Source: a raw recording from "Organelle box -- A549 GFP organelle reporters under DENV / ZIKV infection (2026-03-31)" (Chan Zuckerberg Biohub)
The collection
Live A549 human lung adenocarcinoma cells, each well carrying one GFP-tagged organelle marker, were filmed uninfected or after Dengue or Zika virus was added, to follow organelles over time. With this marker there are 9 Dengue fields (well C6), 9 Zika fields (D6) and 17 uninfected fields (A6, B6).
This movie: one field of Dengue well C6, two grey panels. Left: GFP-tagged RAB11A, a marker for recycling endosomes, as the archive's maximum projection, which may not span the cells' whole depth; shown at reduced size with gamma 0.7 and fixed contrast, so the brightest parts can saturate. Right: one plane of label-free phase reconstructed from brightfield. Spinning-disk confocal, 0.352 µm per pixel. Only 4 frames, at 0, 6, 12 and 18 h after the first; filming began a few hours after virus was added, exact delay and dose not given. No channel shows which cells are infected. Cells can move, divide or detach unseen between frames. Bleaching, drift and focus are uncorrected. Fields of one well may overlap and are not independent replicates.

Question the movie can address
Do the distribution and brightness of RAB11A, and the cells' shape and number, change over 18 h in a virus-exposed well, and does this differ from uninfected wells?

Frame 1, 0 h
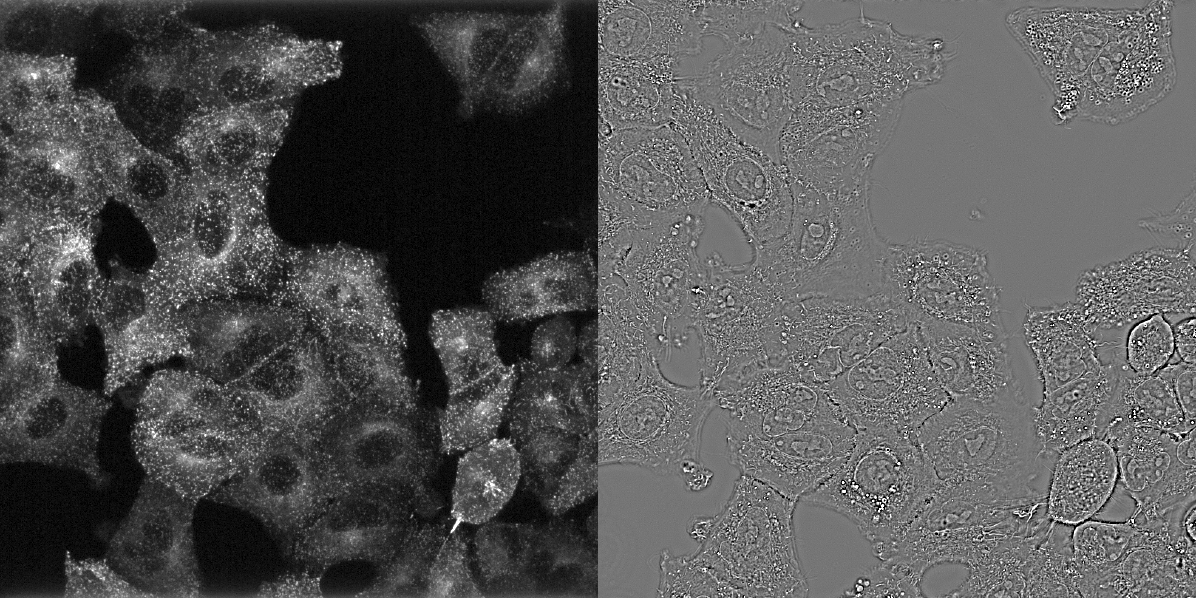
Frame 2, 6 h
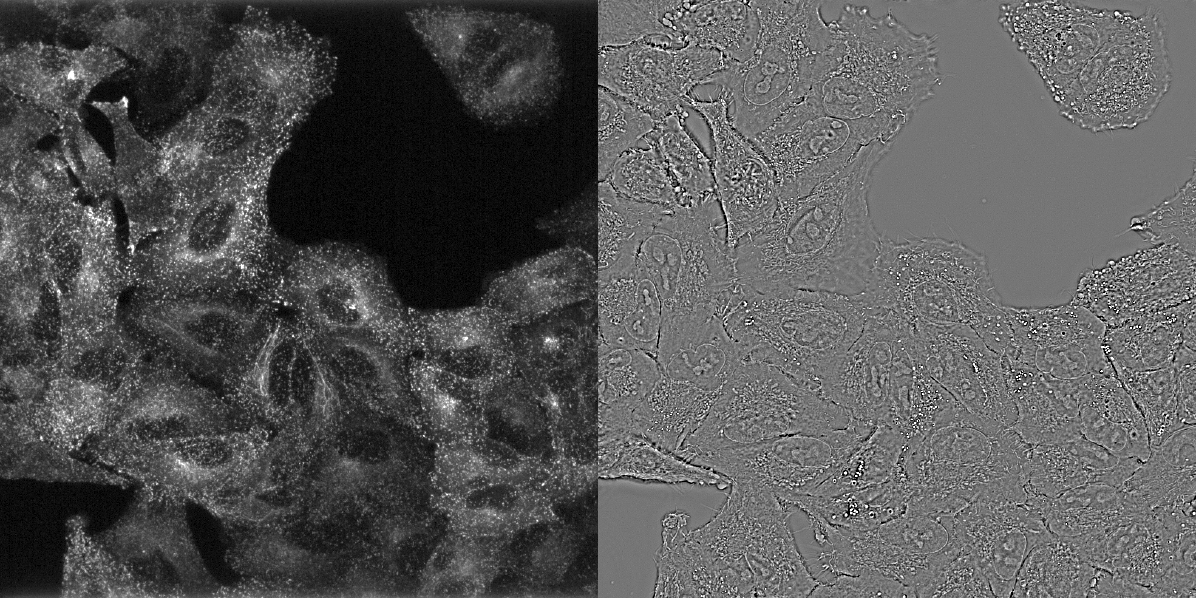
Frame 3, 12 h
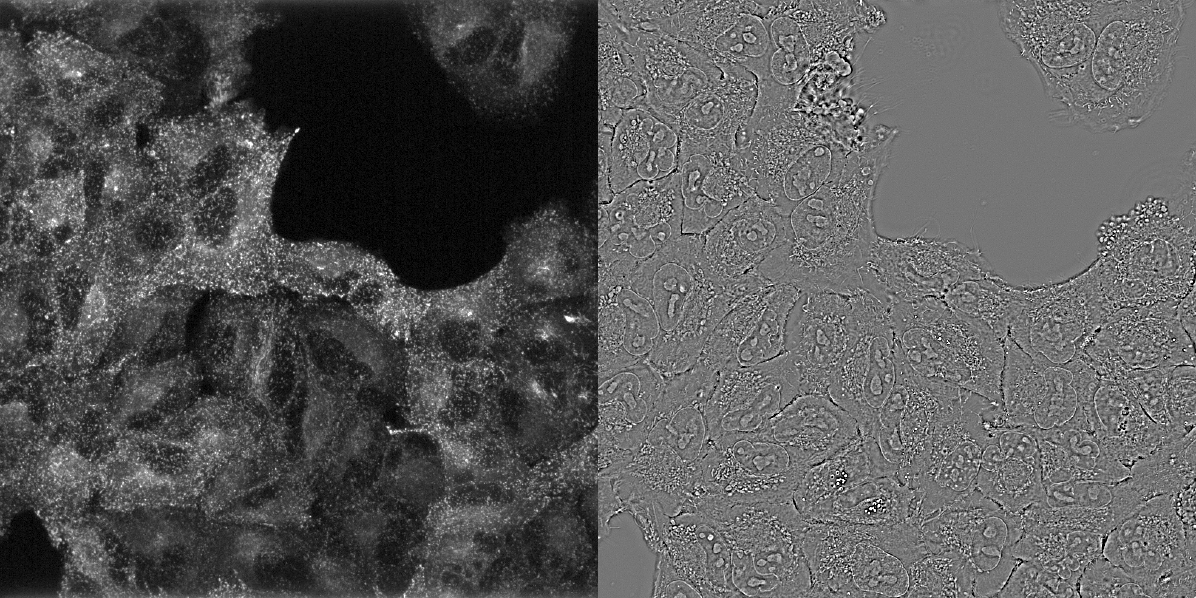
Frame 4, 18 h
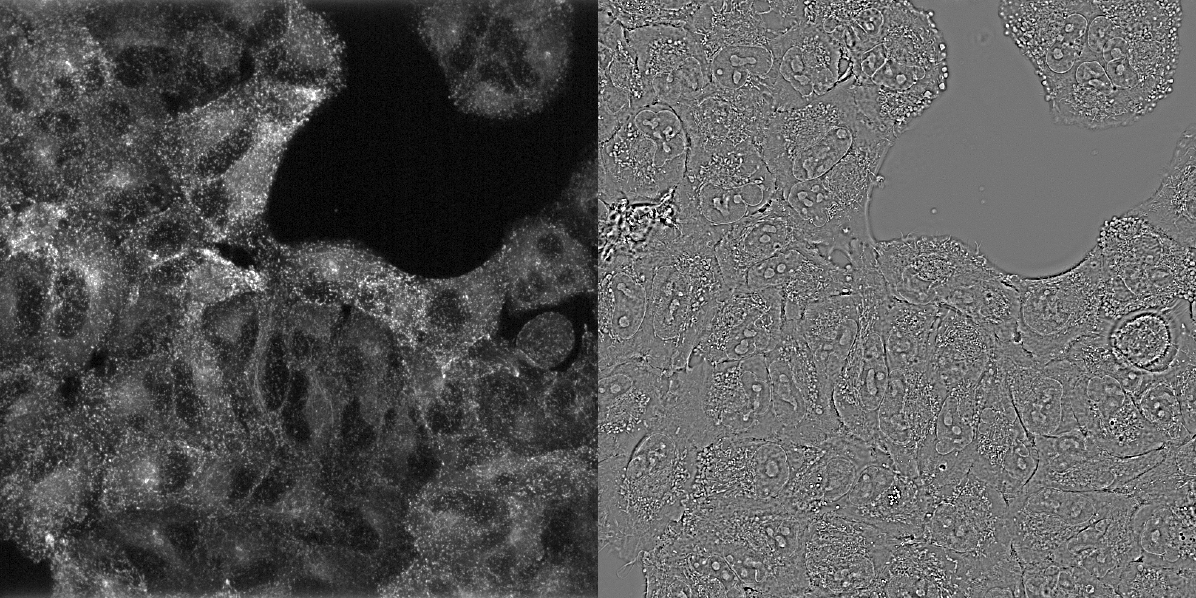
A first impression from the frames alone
Long RAB11A-positive strands bracket and run between nuclei, and persist as the nuclei elongate. Seen: most RAB11A is punctate, but here long, roughly parallel strands flank two nuclear shadows at 6 h and at least one runs between them. At 12 h they form a narrower bundle, and at 18 h thin tracks along elongated nuclei. Established: RAB11 recycling membranes can form tubules moved along microtubules. Inference: a cytoskeletal cage around stretched nuclei may align recycling tubules, or a strand may lie in a nuclear groove or between two closely apposed cells. The notes report similar strands in an uninfected field, so a virus-specific structure is unlikely. The 6 h sampling cannot show whether these are the same strands.

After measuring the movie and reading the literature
Recycling-compartment strands beside two elongated nuclei
In one pair of cells in a dengue-exposed well, a recycling-compartment marker that normally looks like scattered dots formed two continuous lines about 28 micrometres long beside two narrow nuclei; what the lines are, and whether the virus matters, was not shown.

Not tested, because the labels are absent: whether these lines follow microtubules or vimentin, whether they are membrane folds, and whether infection matters. Projection could also have joined puncta or cell margins from different depths.

What is seen is narrow: one cell pair. RAB11A is mostly scattered dots, but at 6 h two lines flank two narrow nuclei. They are 27.3 and 28.3 µm long and unbroken; of 120 random starts in that frame, each allowed its best of up to 24 directions, none was as bright and continuous as either. At 18 h both flanks are again more continuous than nearly all random starts (1/120 each), but at 12 h they are not distinct (7/120 and 28/120). Persistence through 12 h therefore rests on the eye, and identity between frames is unknown.

Three parts of the first reading fail. The line between the nuclei is bright but beaded: all 120 random starts were at least as continuous, and it lies where the nuclear outlines meet. The most obvious 0 h line is a cell contact, a median 0.3 µm from a phase border. The nuclei do not keep elongating: aspect ratios are 2.4–2.6 at 6 h, 2.3–2.9 at 12 h and 2.5–2.75 at 18 h. A round nucleus of 272 µm2 at 0 h, then two of about 164 and 138 µm2, then 215 and 206 µm2, suggests a division (inference; no mitosis seen).

The 6 h flanks lie a median 3.2 and 6.6 µm from the traced borders, and phase striations parallel the left strand at 18 h. The best explanation, about 50%, is recycling membrane along a perinuclear cytoskeletal bundle. The nearest known result I opened describes long RAB11A-positive, KIF13A-dependent tubules; GFP-Rab11A in A549 moves mainly on microtubules. Vimentin bundles in nuclear grooves and overlapping margins are rivals. What is left as new is only the position beside paired elongated nuclei.

Repeats are weak. One of five other movies, dengue field 3, has a strand of similar length that passes (1/120), along a cell edge. Zika bands are shorter (4/120, 5/120). The uninfected arc looks continuous but fails (17/120). So I withdraw the claim that an uninfected repeat shows the virus is not needed. Nor is there a dengue excess: a fixed-threshold scan gave 0/480 starts in virus fields and 17/480 uninfected, but the starts viewed were not clear strands. Other detectors mostly found edges.

The record describes none of this and has no paper. Cytoskeletal and membrane labels, z-stacks and faster frames would decide.

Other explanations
1. Overlapping cell margins, folds or contacts in projection: best reading of the 0 h line (0.3 µm from a border) and the beaded central line; about 25% for the flanks. For: the 18 h left strand reaches the border, and the DENV_3 strand follows an edge. Against: 6 h flanks lie a median 3.2 and 6.6 µm from the border, but a thin overlap need not show in phase. Needs a membrane dye.
2. Vimentin or other intermediate-filament bundle, with recycling membrane or GFP-RAB11A on it: about 15%. For: angular network in DENV_3; vimentin bundles in nuclear grooves of 3T3 cells. Against: the search found no report of RAB11A on such bundles. Needs vimentin staining.
3. Virus-induced cytoskeletal rearrangement: about 5–10%, untested. For: vimentin is rearranged by DENV/ZIKV; strands passing measurement are in dengue fields. Against: two dengue fields of one well, infection unmarked, an uninfected arc by eye, and published aggregates are compact, not long flank lines.
4. One grooved or lobed nucleus at 6 h: not excluded then; outlines separate at 12 and 18 h.
5. Chance alignment of puncta: unlikely for 6 h flanks (0/120 each), possible at 12 h (7/120, 28/120).

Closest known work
Nearest opened: PMC9081326, a KIF13A review: long tubular recycling endosomes, perinuclear to cortical, positive for RAB11A and transferrin. Same: long RAB11A-positive tubules. Left as new: only their position beside two elongated nuclei, in one cell pair.
PMC6946661 (opened): GFP-Rab11A in A549 moves mainly on microtubules; same protein and cell line, puncta tracked; the passages read do not report long strands.
PMC7590159 (opened): vimentin bundles, co-aligned with microtubules or actin, in nuclear grooves of 3T3 cells; no endosome marker.
PMC12863304 (opened): paclitaxel bundles of microtubules and vimentin beside deformed nuclei; drug-induced, RAB11A not in the passages read.
PMC12968617 (opened): vimentin forms compact perinuclear aggregates on DENV infection (U2OS).
PMC10766649, PMC8699624, PMC13288479 (not opened; abstracts): cytoskeletal or perinuclear rearrangement in flavivirus infection.
PMC13369889 (not opened; abstract): KIF13A–Rab11a in cytokinesis.

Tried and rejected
Oriented line filter per field: similar in all fields, but mostly marks nuclear edges and junctions. Skeleton-length ranking: missed the 6 h strands, so its counts are not evidence. Structure-tensor coherency: 6 h flanks rank about 6th and 8th of 339 peaks, but top hits include many edges and the DENV_3 strands rank about 205th. Ridge intensity variation: 0.23–0.25 for 6 h flanks, 0.24 for the 0 h contact, so it does not separate strand from contact. One fixed threshold (run >= 1.2, mean >= 1.6) on 40 starts per frame, target region excluded: 0/320 in the two dengue fields, 0/160 in Zika, 17/480 uninfected (14 of them in uninfected1_2). Seven of the 17 starts were viewed: several are near a free cell edge, where local background falls, or in bright cytoplasm, and none is a clear strand. It is therefore not a strand rate, but it gives no support for a dengue excess.

